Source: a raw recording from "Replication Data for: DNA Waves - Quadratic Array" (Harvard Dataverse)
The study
Cell-free polymer physics, with no cells or enzymes. Solutions of purified, stained DNA are driven by pressure through a microfluidic channel holding a square array of fixed micropillars (pitch about 18 µm). DNA length (1 to about 166 kbp), concentration, buffer and pressure vary between recordings.

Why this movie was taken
It is one of a pressure series on 1 kbp DNA, among the shortest used, at 422 ng/µL in 5x TE with beta-mercaptoethanol (inferred 3%). Nominal pressure is 2000 mbar; when it was switched on or off is unknown. Single view, widefield fluorescence, 10x. Grey is DNA-bound dye (YOYO-1 per the paper), roughly following local DNA amount and illumination; pillars and walls are dark. Single molecules are not resolved. 225 consecutive raw frames, 21.0 ms apart (19 ms exposure), 4.97 to 9.68 s into a 15 s recording; about 1.60 µm per pixel (inferred). Contrast is fixed within this movie and not comparable with others. Flow direction is not recorded, and fluid may pass several pillars between frames. The excerpt was not chosen for what it shows and may be uneventful.

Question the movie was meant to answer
At this pressure, is the DNA fluorescence between the pillars uniform and steady, or does it vary in space or time?

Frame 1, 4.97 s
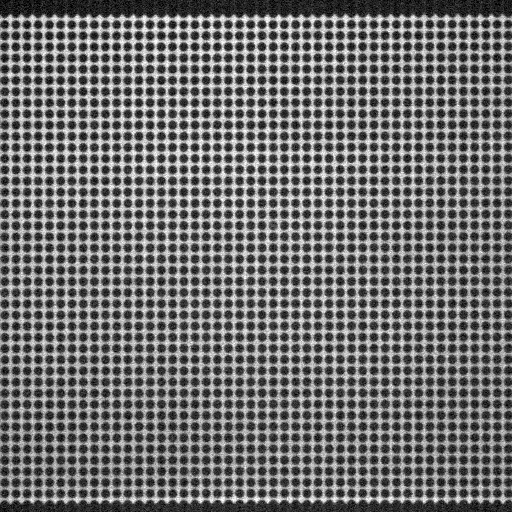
The system is a solution of purified, dye-stained 1 kbp DNA inside a microchannel, pushed between fixed pillars about 18 µm apart. Each molecule is only about 0.34 µm long, a few times DNA's stiffness length, so it forms a small, loose coil that should relax within roughly a millisecond. Scaling from a published value for 10 kbp DNA [PMC9611613], 422 ng/µL is probably at most about half the concentration where such coils begin to overlap, so they should not entangle strongly. As fluid squeezes through the gaps, shear and extension can stretch and align polymers. In other work, long polymers that relax slowly store elastic stress from pillar to pillar, and flow can become unstable, redistributing molecules [PMC10893274]. This recording asks whether very short DNA does anything similar at a nominal 2000 mbar.

At 4.97 s, the DNA fills the spaces between pillars with no waves or clumps along the channel, but it is not even across it. The YOYO-1 signal falls gently from one side wall to the other, probably mostly through uneven illumination. The lanes of gaps touching the side walls break that trend: beside the dimmer wall the lane is about 17% brighter than the next one in, whereas in the 50 mbar recording the two match. The DNA is therefore probably denser there. The dimmer narrow gaps probably reflect blur from neighbouring dark pillars, and the fine grain looks like camera noise. One frame cannot show whether the solution is flowing.

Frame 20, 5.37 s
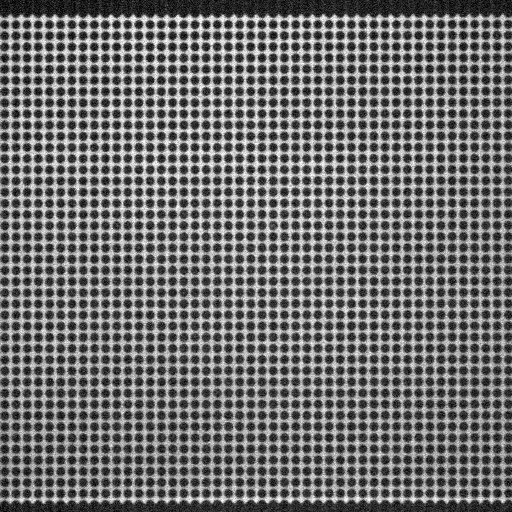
The DNA holds its distribution between the pillars for 0.4 s, hundreds of my estimated relaxation times for 1 kbp coils. No denser or depleted wave drifts along the channel, and the fine grain changes from frame to frame without building into patches, as camera noise would. The denser-looking lanes beside the side walls persist; the one at the dimmer wall is within about 1% of its starting signal, too small a change to read yet.

Diffusion is unlikely to be hiding larger patterns. Coils this short probably diffuse at several µm² per second, so they would need seconds or longer to even out a concentration difference one pillar spacing wide. The wall lanes can therefore last, and any patches several pillars across should still be visible. Probably the coils recoil too quickly to carry much elastic stress from one pillar to the next. However, fluid at rest could also look like this, and fast flow could smear small fluctuations within one exposure.

The gentle fall in YOYO-1 signal across the channel also holds still, which favours uneven illumination without excluding a steady concentration gradient.

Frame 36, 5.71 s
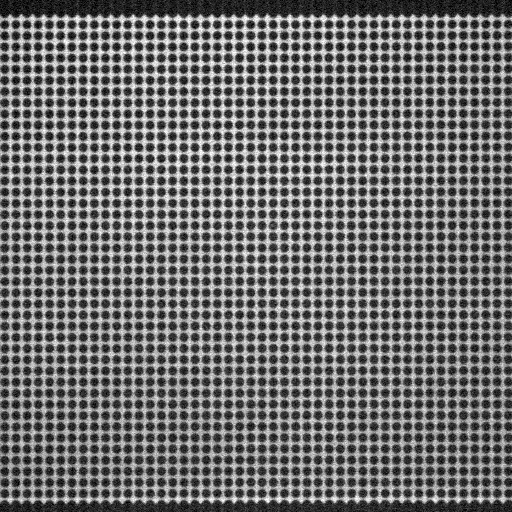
The short DNA coils show no wave or patch travelling along the channel over this third of a second, even where frames differ most, and those differences look like camera grain. One slow change has begun: in the denser lane beside the dimmer wall, the YOYO-1 signal is now about 1.4% below its starting level, and the next lane in has lost about 1%. The absence of waves now spans about 0.74 s, which argues against ones that repeat within that time and are strong and wide enough to see here; slower or weaker ones remain possible.

The whole array has faded by only about 0.3%, so bleaching in place, which should follow the light and dim neighbouring lanes alike, does not explain a loss concentrated at one wall. Solution with slightly less DNA may be replacing the denser solution there, although this early drop is small.

One pillar near mid-channel carries a faint extra signal that stays in place. The same pillar is brighter in the recordings at 50 to 1500 mbar too, so it is a lasting feature of the device, perhaps a pillar defect or firmly stuck DNA, and says nothing about the flow.

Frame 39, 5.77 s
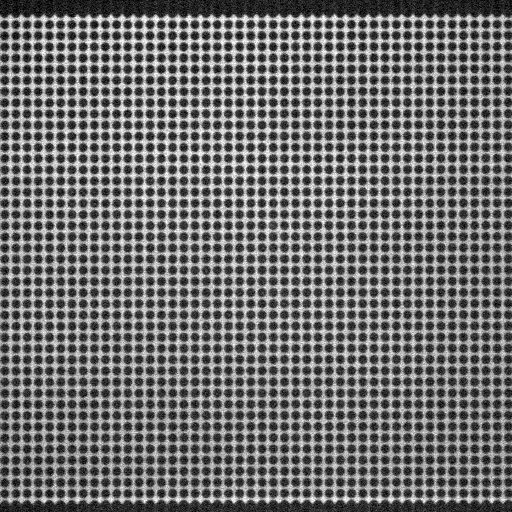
The short DNA coils keep the same distribution, with no visible change over these 63 ms. Neighbouring frames 21 ms apart show only shifting grain, even where they differ most, and no group of gaps brightens or dims together; the slow fade beside the dimmer wall is far too gradual to see in this time. This adds a check on fast behaviour: patches several pillars wide that formed or swept past within a few frames should have appeared here if their contrast exceeded the noise. Anything that came and went well within one 19 ms exposure would be averaged away.

The YOYO-1 signal roughly reports how much DNA is present, not how its molecules are shaped. If fluid is flowing, coils could be stretching and recoiling at each gap without changing the local brightness. The absence of waves therefore argues against fast redistribution of DNA, but cannot show that the coils are undeformed.

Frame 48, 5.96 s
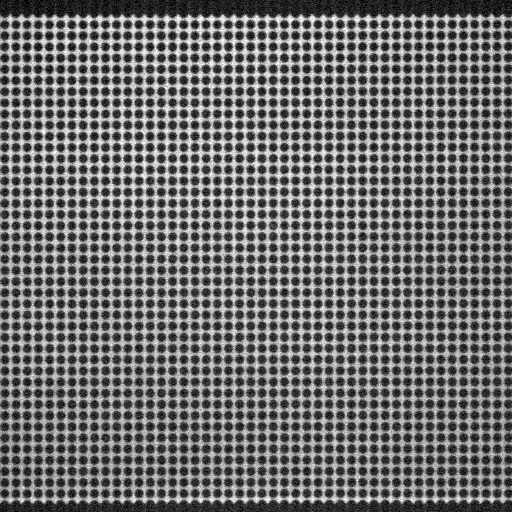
The 1 kbp DNA still forms no wave or patch along the channel over this 0.19 s, but the denser solution beside the dimmer wall keeps thinning. There the YOYO-1 signal is now about 2.4% below its starting level, and the next lane in has lost about 1.8%, while the array as a whole has lost about 0.6%. Strong pulsing with periods up to about 1 s is also unlikely.

Diffusion into the array cannot explain this alone, because DNA leaving the wall lane would first raise its neighbour, and both are falling. More likely, flow along the wall carries in solution that holds less DNA than before, as if a denser streak from upstream is running out.

In other work, flowing polymers can drift away from walls and leave a depleted layer. Here the wall lanes are brighter than their neighbours, so no wide depletion exists; a layer around these small coils would be too thin to resolve. Slow settling of the channel material could also change the signal near a wall, but it would not readily account for so local a loss.

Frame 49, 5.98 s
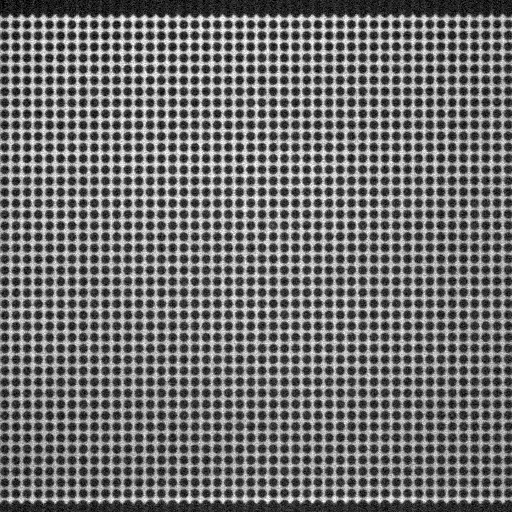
The 1 kbp DNA keeps its distribution over this single 21 ms step. The frames differ only in fine grain, and no group of neighbouring gaps gains or loses YOYO-1 signal together. By my estimate, a coil diffuses only about half a micrometre in this time, so diffusion could not have erased a patch even one pillar spacing wide between the two frames. Flow could have carried one away, but then the replacement solution looks the same.

Around individual pillars, the DNA shows no bright or dark streak on one side beyond the slight lopsidedness also present at 50 mbar, which is probably optical. In other work, elastic polymers flowing past obstacles form low-DNA zones between pillars and vortices that gather and shed DNA [PMC10893274]. Their absence fits coils that relax too fast to hold such structures, although blur in these narrow gaps could hide small ones.

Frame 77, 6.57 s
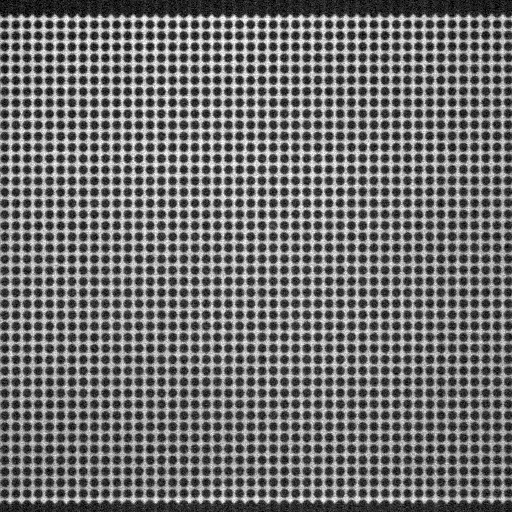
The 1 kbp DNA beside the dimmer wall goes on thinning over this 0.59 s: the lane's YOYO-1 signal is now about 3.5% below its starting level, with a smaller loss one lane in. Elsewhere the grain reshuffles and no wave forms or travels along the channel in the 1.6 s so far.

The DNA also shows no growing bright rim on the pillars and no gap filling with trapped material, so there is no sign of progressive sticking or clogging that could redirect fluid.

Whether such coils can carry elastic stress between pillars depends on speed. With my estimated relaxation time of about a millisecond or less, fluid would need to cross one 18 µm pitch in about that time, roughly 18 mm/s or faster, for a coil to arrive still stretched. In a related pillar device, 2 bar drove a DNA solution at about 17 mm/s [PMC9611613]. If the speed is similar here, these coils are near that limit at most, so my earlier suggestion that they relax too quickly to link one pillar to the next is less secure.

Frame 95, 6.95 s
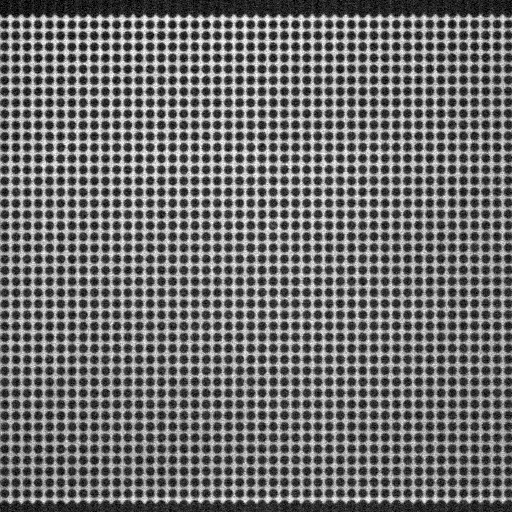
The 1 kbp DNA forms no wave along the channel over this 0.38 s, while the lane beside the dimmer wall has now lost about 4.4% of its YOYO-1 signal. Regular waves with periods up to one or two seconds become less likely; what changes is a slow, one-way thinning.

The loss has the direction of the channel in it. The bright lane runs unbroken along the wall and thins equally along the whole visible length of about 0.8 mm. A streak so long, narrow and even is what solution carried parallel to the walls would draw. Around single pillars, the gaps along and across the channel keep the same balance as at 50 mbar, so neither set is enriched or emptied. The sense of flow remains unknown, because no front is seen crossing the field.

The coils are numerous, by my estimate giving an elastic stiffness of about 1 to 2 Pa, similar to water's viscous stress at a shear rate near 1,000 per second. The missing waves therefore probably reflect the coils' short memory rather than too few molecules, but the frames cannot test this.

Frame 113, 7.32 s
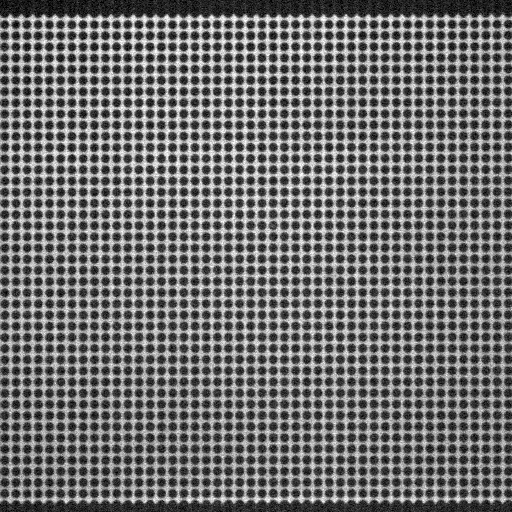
The 1 kbp DNA still forms no travelling wave over this 0.37 s, and the wall lane's YOYO-1 signal is now about 5% below its starting level.

Being mid-array gives the absence of waves some weight. In other work, shedding at one pillar can upset the flow at those downstream [PMC10893274]. These coils have probably already squeezed through many gaps upstream, yet they arrive without a wave. What does reach this place is a set of streaks parallel to the walls, which more likely records how the solution entered the array than an elastic disturbance. Weaker disturbances, or ones that grow only farther downstream, remain possible.

The channel itself gives a hint about the pressure. Its side walls stand about half a micrometre farther apart than in the 50 mbar recording of the same place, as expected if the soft channel is inflated, and that width has not visibly changed since the start. The pressure was therefore probably on and steady, which favours flowing solution over rest. A wider wall gap may add to the wall lane's extra signal, but a constant width cannot explain its fade.

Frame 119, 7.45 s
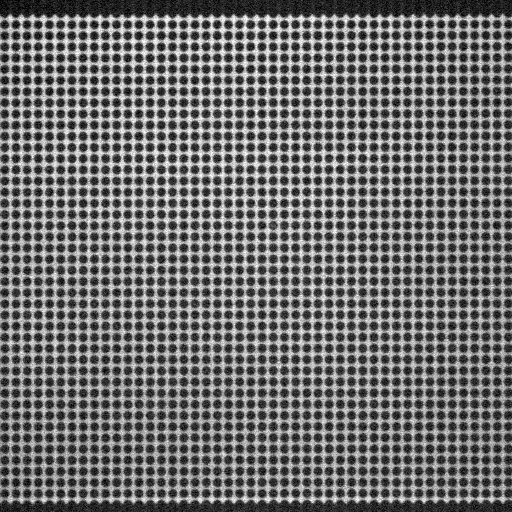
The 1 kbp DNA keeps its distribution over this 0.13 s, with no visible change. In each 21 ms step only the grain reshuffles, and where frames differ most no group of gaps gains or loses YOYO-1 signal together. The lane beside the dimmer wall stays about 5% below its starting level, and its slow thinning is too gradual to show in so short a time.

The DNA also appears well dispersed, since no bright speck or streak of clumped material stands out from the grain in the open gaps. Negatively charged backbones repel one another, and the stated buffer contains no agent expected to condense DNA, so the coils probably stay separate; small or faint clusters would go unseen. Without such natural tracers, the frames cannot show fluid speed or direction. Flow is inferred only from the slow changes in the lanes parallel to the walls.

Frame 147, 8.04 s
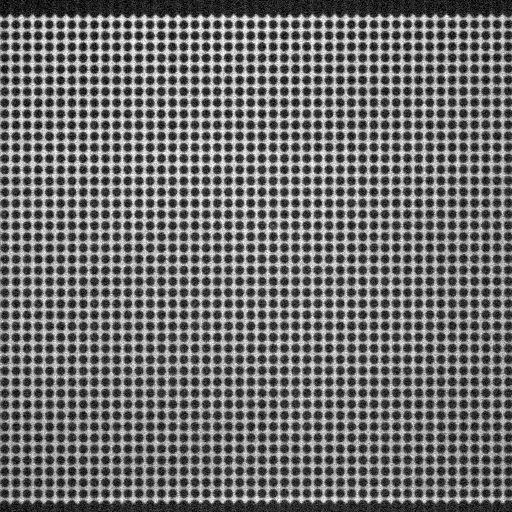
The 1 kbp DNA beside the dimmer wall thins further over this 0.59 s, to about 6.3% below its starting level, and fainter lanes elsewhere change too. One slightly bright lane about a quarter of the way in from the brighter wall has lost about 1.6%, while the lanes toward the dimmer side, short of the wall, have not changed. No wave forms or travels along the channel in 3.1 s. Bleaching would not pick out single lanes, so this again suggests that streaks of denser solution are giving way to more even solution.

Another property of short DNA probably favours the absence of waves, whatever the flow speed. By my estimate, a relaxed 1 kbp coil already spans roughly 0.18 µm end to end, against a full length near 0.34 µm, so it can stretch only about twofold. A 166 kbp molecule, the longest in the study, could stretch more than twentyfold. Even if fluid is squeezing coils through the gaps faster than they relax, each can add only limited extra elastic stress, leaving less to destabilise the flow. The frames fit this idea but cannot test it, because coil shape is unresolved.

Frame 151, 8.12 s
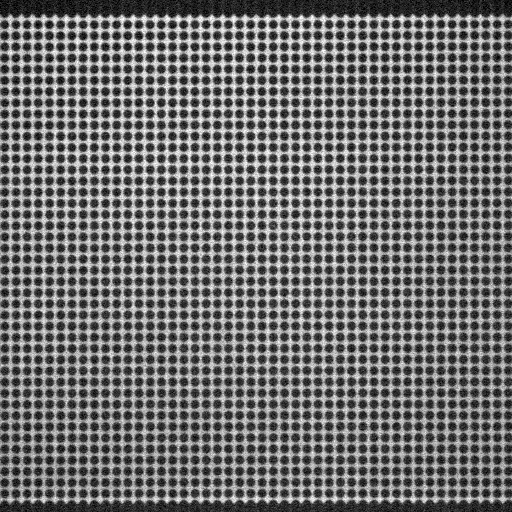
The 1 kbp DNA keeps its distribution over these 84 ms, with no visible change. Only the grain reshuffles from one 21 ms step to the next, and no group of gaps gains or loses YOYO-1 signal together. Nothing wave-like has appeared in about 3.15 s.

The absence of waves in the DNA is not the same as steady flow. Fluid that swirls or changes speed moves little visible signal where neighbouring solution is nearly alike. The streaks give a limited check: strong swirling across several lanes would blend the bright wall lane into its neighbours, and it remains one or two lanes wide along the whole field. Lasting large-scale mixing across the channel is therefore unlikely, though small eddies within a gap would go unseen. Ordinary inertial eddies are also unlikely. Even at the roughly 18 mm/s considered earlier, I estimate a Reynolds number below one at the pillar scale, far below where wakes behind pillars usually start to shed vortices.

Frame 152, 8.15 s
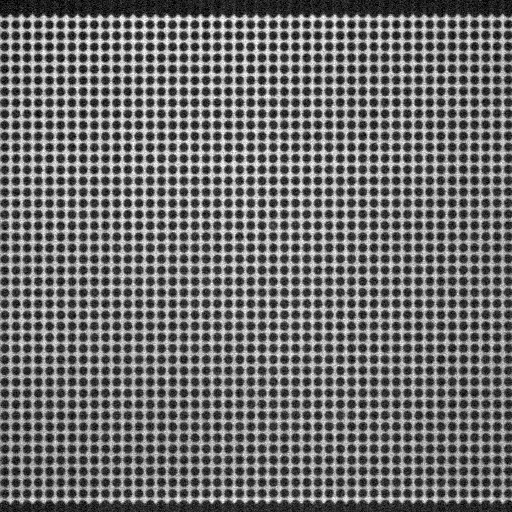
The 1 kbp DNA keeps its distribution over this single 21 ms step, with no visible change. Only the grain reshuffles, even where the frames differ most, and no group of neighbouring gaps gains or loses YOYO-1 signal together.

The grain is unlikely to be the DNA's own random crowding and thinning. By my estimate, 422 ng/µL puts nearly 400 molecules in each cubic micrometre, or about 1,000 under one pixel for every micrometre of depth. Chance differences in their number would therefore be only about 1% for a channel roughly 10 µm deep, close to the depth of related devices [PMC10893274]. The flicker in the gaps is about ten times larger, and about half as much appears over the pillars and side walls, where little DNA is expected, so camera and photon noise dominate. Any fast redistribution must be weaker or narrower than that noise lets us see.

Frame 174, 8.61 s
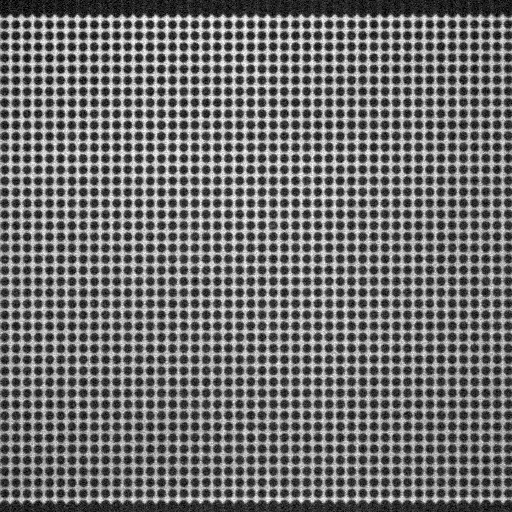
The 1 kbp DNA beside the dimmer wall continues to thin over this 0.46 s, to about 7% below its starting level, more slowly than at first. Elsewhere only the grain reshuffles visibly, and no band or depleted patch travels along the channel in 3.6 s.

For flow to bunch DNA, it must do more than carry molecules along. In models of polymer solutions, uneven elastic stress drives chains across the flow [PMC6473764], while osmotic pressure pushes them apart again. Here, by my estimate, osmotic pressure is at least 1 to 2 Pa, about the same as the relaxed coils' elastic stiffness. Elastic stress would therefore probably have to rise well above its resting scale to sustain dense patches, which is hard for coils that relax quickly and stretch little. A steady drift toward the walls could build a dense wall lane, but under constant pressure it should hold that lane rather than let it fade. A denser streak left over from upstream therefore seems the better explanation, though neither process is seen directly.

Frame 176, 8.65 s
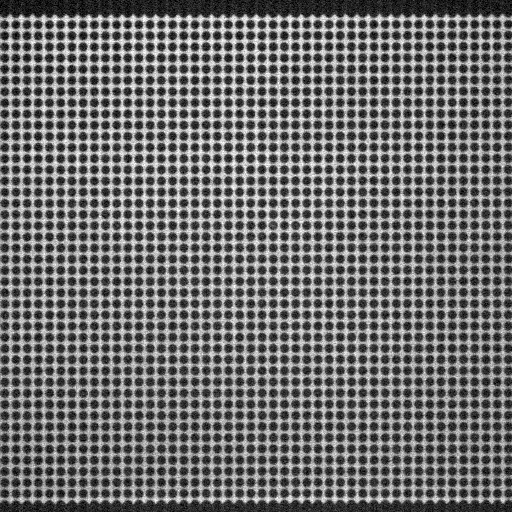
The 1 kbp DNA keeps its distribution over these 42 ms, with no visible change. Only the grain reshuffles, and no group of neighbouring gaps gains or loses YOYO-1 signal together, even where frames differ most. No travelling wave has appeared in about 3.7 s.

One refinement to my earlier figures: the 0.34 µm length is for bare DNA. YOYO-1 slides between base pairs and lengthens the molecule, in other work by about 36% at full saturation [PMC3799460]. The staining level is not given here, but even near saturation the coils would probably relax only about twice as slowly, still within a few milliseconds at most. The dye would therefore modestly lower the flow speed needed to keep coils stretched between pillars, without making them behave like long DNA. The missing waves cannot test this.

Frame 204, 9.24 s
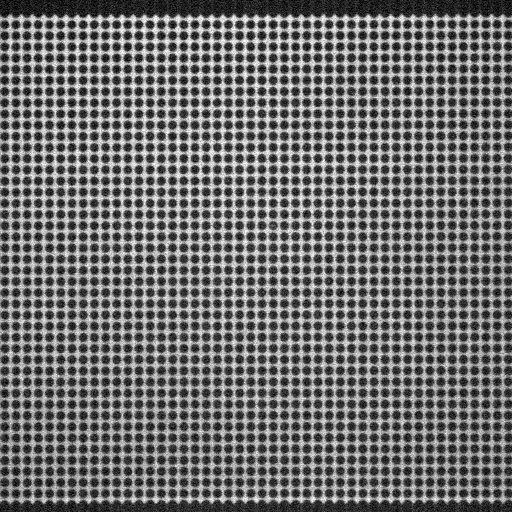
The 1 kbp DNA beside the dimmer wall thins again over this 0.59 s, to about 8% below its starting level, and the next lane in is down about 4%. Only grain changes visibly elsewhere, and no band travels along the channel in about 4.3 s.

The way the lanes fade speaks against fluid at rest. By my estimate, diffusion would fade a pattern repeating every pillar spacing within a second or two, but one repeating every five spacings would take roughly half a minute. In 4.3 s a coil moves only about 7 µm, less than half a spacing. Diffusion could pass DNA from the wall lane to its neighbour, but that neighbour would then gain, and it has lost. The missing DNA has therefore probably been carried out along the channel and replaced by solution with less of it. The lanes several spacings in hold steady, so they are not visibly taking up the loss. A slow change in channel depth near the wall remains a less likely alternative.

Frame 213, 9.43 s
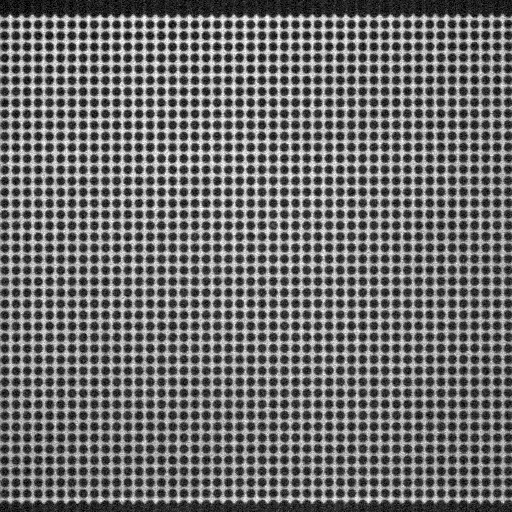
The 1 kbp DNA changes little over this 0.19 s: only the grain reshuffles visibly, and the lane beside the dimmer wall stands about 8.4% below its starting level. Over about 4.5 s the DNA has been uniform along the channel within the noise, but not across it, where streaks parallel to the walls have been slowly fading.

A loss of signal does not show that molecules break. In other work, illuminated YOYO-1 can damage and eventually cut DNA, and beta-mercaptoethanol is added to slow this. Cut fragments would keep most of their dye, so brightness could hold while the coils became shorter and relaxed even faster. Such damage should affect every lit lane, unlike the fade seen here. It is probably minor, especially if flow keeps bringing in fresh molecules, but cutting cannot be seen directly.

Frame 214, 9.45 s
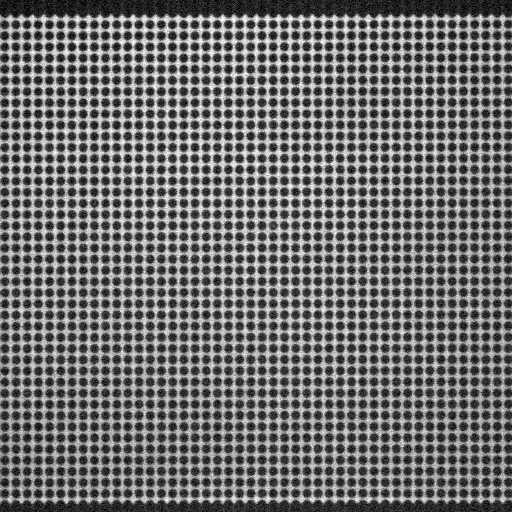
The 1 kbp DNA keeps its distribution over this single 21 ms step, with no visible change. Only the grain reshuffles, even where the frames differ most, and no group of neighbouring gaps gains or loses YOYO-1 signal together.

Two time scales should be kept apart. From frame to frame, across about 4.5 s, no frame holds a wave or a brief burst of dense patches above the noise. Over seconds, the lane beside the dimmer wall and several fainter lanes lose signal. One limit remains on the fast scale: at about 17 mm/s, the speed reported for a related device at 2 bar [PMC9611613], solution would pass about 18 pillars within one exposure. Patches shorter than that along the channel, if carried with the fluid, would be smeared into streaks. The absence of broad waves fits coils that relax fast and stretch little, but the frames do not show coil shape.

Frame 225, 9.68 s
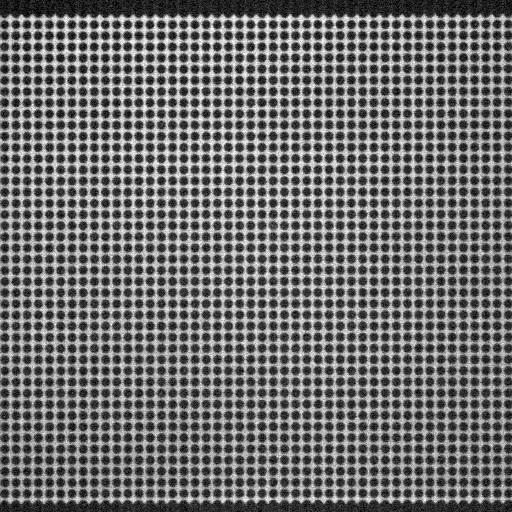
The 1 kbp DNA shows no wave or travelling patch over this last 0.23 s, and none across the whole 4.7 s excerpt. A travelling pattern about ten pillars long, if not blurred by flow, would have to vary by less than about half a percent to stay hidden. The slow change is larger: the lane beside the dimmer wall ends about 9% below its starting level, yet is still the densest-looking on that side. The brighter lanes have generally faded most, while the whole array has lost only about 1%.

Taken together, the solution was probably flowing along the walls, carrying streaks of slightly denser DNA that faded as more even solution arrived. Fast recoil and limited stretch would explain why the pillars did not gather such short coils into waves, though the frames do not show coil shape or speed. Testing this would need tracer particles to show the speed, and longer DNA under the same pressure, concentration and buffer. Waves appearing only with the longer molecules would point to slow relaxation and greater stretch as what allows flow to redistribute DNA. A longer recording after the pressure is switched on would show whether the wall lanes fade fully.

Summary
Purified 1 kbp DNA forms small coils that pressure can push through the gaps between pillars. There, shear and extension can stretch a coil, which then recoils, probably within about a millisecond. In other work, long DNA that recoils slowly gathers into travelling waves in such arrays [PMC10893274].

Here no wave formed. Along the channel the DNA stayed uniform in every frame, with only grain changing. Across the channel it was uneven: at 4.97 s the lanes of gaps beside both side walls were about 15 to 20% brighter than the 50 mbar recording would predict, with fainter streaks between. From 4.97 to 9.68 s, the lane at the dimmer wall lost about 9% of its YOYO-1 signal and its neighbour about 4%, while the whole array lost about 1%. No clogging appeared.

The solution was probably flowing along the walls, carrying denser streaks from upstream that slowly ran out. Bleaching would not pick out single lanes, and diffusion would have raised the neighbouring lane. Fast recoil, roughly twofold maximum stretch and osmotic pressure probably all resisted bunching by the pillars. Coil shape and flow speed are unseen.

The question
The DNA fluorescence varied in both space and time, but only slowly and in lanes parallel to the walls. Along the channel and from frame to frame it was uniform and steady within the noise. The wall lanes at 4.97, 7.32 and 9.68 s show the slow fade; the 21 ms step to 5.98 s and the steps around 8.12 s show the lack of fast change.

The movie answers the question well for broad patterns. Travelling patterns about ten pillars long above about half a percent are excluded, unless flow blurred them. It cannot exclude weaker variation, or patches smeared within one exposure. Pressure was probably on, since the channel is about half a micrometre wider than at 50 mbar and keeps that width.

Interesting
The wall lanes are denser-looking, not depleted. The same excess is stronger at 1500 mbar, where it also fades, and small or absent at 300 mbar and below, where nothing fades. I am confident of the pattern, but not of its cause: denser solution left upstream, drift toward the walls, or a widened wall gap. Recording from before the pressure is switched on until the lanes stop changing, with an inert dye as control, would separate these.

The streaks run unbroken for about 0.8 mm and fade equally along that length, which suggests flow but hides its sense and speed. I am fairly confident that the solution was moving. Tracer particles with short exposures would test this.

One pillar near mid-channel keeps a faint extra signal here and in all four lower-pressure recordings. It is a lasting device feature, either a defect or firmly stuck DNA. My confidence in adsorption is low. Imaging that pillar before loading, after rinsing and after DNase treatment would test it.

